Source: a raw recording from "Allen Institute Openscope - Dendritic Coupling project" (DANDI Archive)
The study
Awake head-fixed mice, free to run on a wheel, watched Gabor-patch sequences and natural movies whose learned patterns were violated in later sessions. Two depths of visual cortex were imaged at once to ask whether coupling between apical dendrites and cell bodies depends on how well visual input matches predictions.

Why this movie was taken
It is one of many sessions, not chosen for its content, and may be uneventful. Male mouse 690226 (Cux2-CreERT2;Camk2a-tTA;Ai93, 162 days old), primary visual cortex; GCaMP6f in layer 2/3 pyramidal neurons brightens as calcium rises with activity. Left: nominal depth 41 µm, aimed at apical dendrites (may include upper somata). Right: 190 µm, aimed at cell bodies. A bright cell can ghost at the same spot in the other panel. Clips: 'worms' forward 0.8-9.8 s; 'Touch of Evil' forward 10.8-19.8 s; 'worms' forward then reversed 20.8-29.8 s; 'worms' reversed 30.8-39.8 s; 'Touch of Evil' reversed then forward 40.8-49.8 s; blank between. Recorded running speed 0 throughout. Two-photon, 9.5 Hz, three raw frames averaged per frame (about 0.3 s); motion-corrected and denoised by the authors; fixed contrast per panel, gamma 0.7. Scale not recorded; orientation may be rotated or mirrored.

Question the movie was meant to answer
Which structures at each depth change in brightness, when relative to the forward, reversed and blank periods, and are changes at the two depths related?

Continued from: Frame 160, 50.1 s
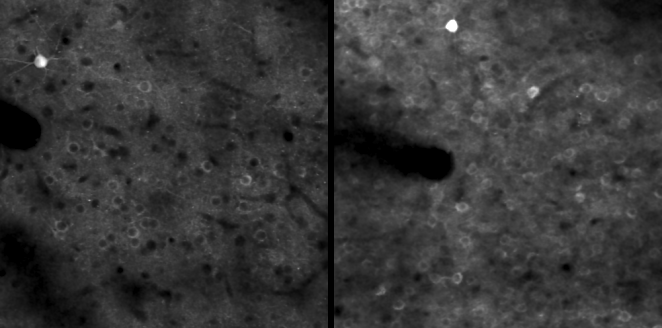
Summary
Layer 2/3 pyramidal neurons combine visual input near the soma with feedback on apical tufts, and GCaMP6f reports the calcium that spikes or dendritic events admit. Here most cells rest as dim rings, and small, changing subsets fire brief transients. Much of this is tied to the film: when forward 'Touch of Evil' returns late in the movie, many of the same neurites and somata fire again in the same order, 34 s later. Other work also finds sparse, precisely timed episodes in V1 during natural movies [PMC8397750].

The filled shallow neuron bursts across its arbor at 0.6 s and 20.2 s, both in blanks, and weakly at 28.0 s, mid-clip. The brightest deep neuron fires at 11.7 s and twice around the later switch, at 45.4–45.7 and 46.6–46.9 s; its slowly fading shallow ghost suggests slow somatic clearance.

Deep somata show the broadest joint activity at 33.7 s, about 3 s into reversed 'worms', nearly matched at 46.9 s. Shallow cells have a separate joint event at 29.0 s. The mouse was stationary, so running explains none of this.

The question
The movie shows what changes: deep somata and proximal dendrites (11.7, 33.7, 46.0 s), and shallow upper somata, neurites and one whole arbor (0.6, 8.8, 20.2 s). Activity occurs in forward, reversed and blank periods. The deep plane is usually quiet in blanks, but so is reversed playback at 35.6 s, and the probable reversals bring no population-wide burst beyond that of forward playback. Content matters: patterns at both depths repeat between the two starts of forward 'Touch of Evil' and, more weakly in the deep plane, of forward 'worms', but show little likeness between the two films. Direction may matter too: two deep cells fire strongly in both reversed 'worms' segments (26.5–28.0 and 33.7–34.0 s) and in no forward one. With so few presentations this cannot be settled.

Coupling between depths is not shown. Some matching signals are ghosts (20.2, 47.3 s), though a real deep cell fires almost beneath the filled neuron at 43.2 s. The neurites almost above a deep soma at 21.4 s also light without it (1.6, 6.9, 41.6 s). Another neurite is active before the soma below it fires, in both forward 'Touch of Evil' segments. Shared film drive could produce such order in separate cells.

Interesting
1. The filled shallow neuron bursts strongly yet has a filled nucleus, and its soma needs nearly 10 s to dim. Overexpression or poor calcium control could make it unrepresentative. I am fairly sure it is atypical, unsure why. Test: follow it across days, measure its decay times, and record electrically to count spikes per event.

2. A shallow neurite is lit from 12.6 to 14.8 s and the deep soma beneath fires at 15.4 s; the sequence returns at 46.7 and 49.5 s. It could be tuft input leading somatic firing, or two cells tuned to successive scenes. I am confident of the repeat, not of the link. Test: trace the trunk in a volume stack, then repeat the clip with scenes shuffled.

3. Some beaded neurites reactivate without a lit soma: shallow corner puncta are bright at 0.0 s, dark at 11.7 s and lit for about 3 s from 24.6 s. This could be local dendritic activity, or spikes from an unseen soma. I am confident of the recurrence, not its source. Test: sparse labelling, volumetric tracing, and simultaneous imaging of the parent soma.

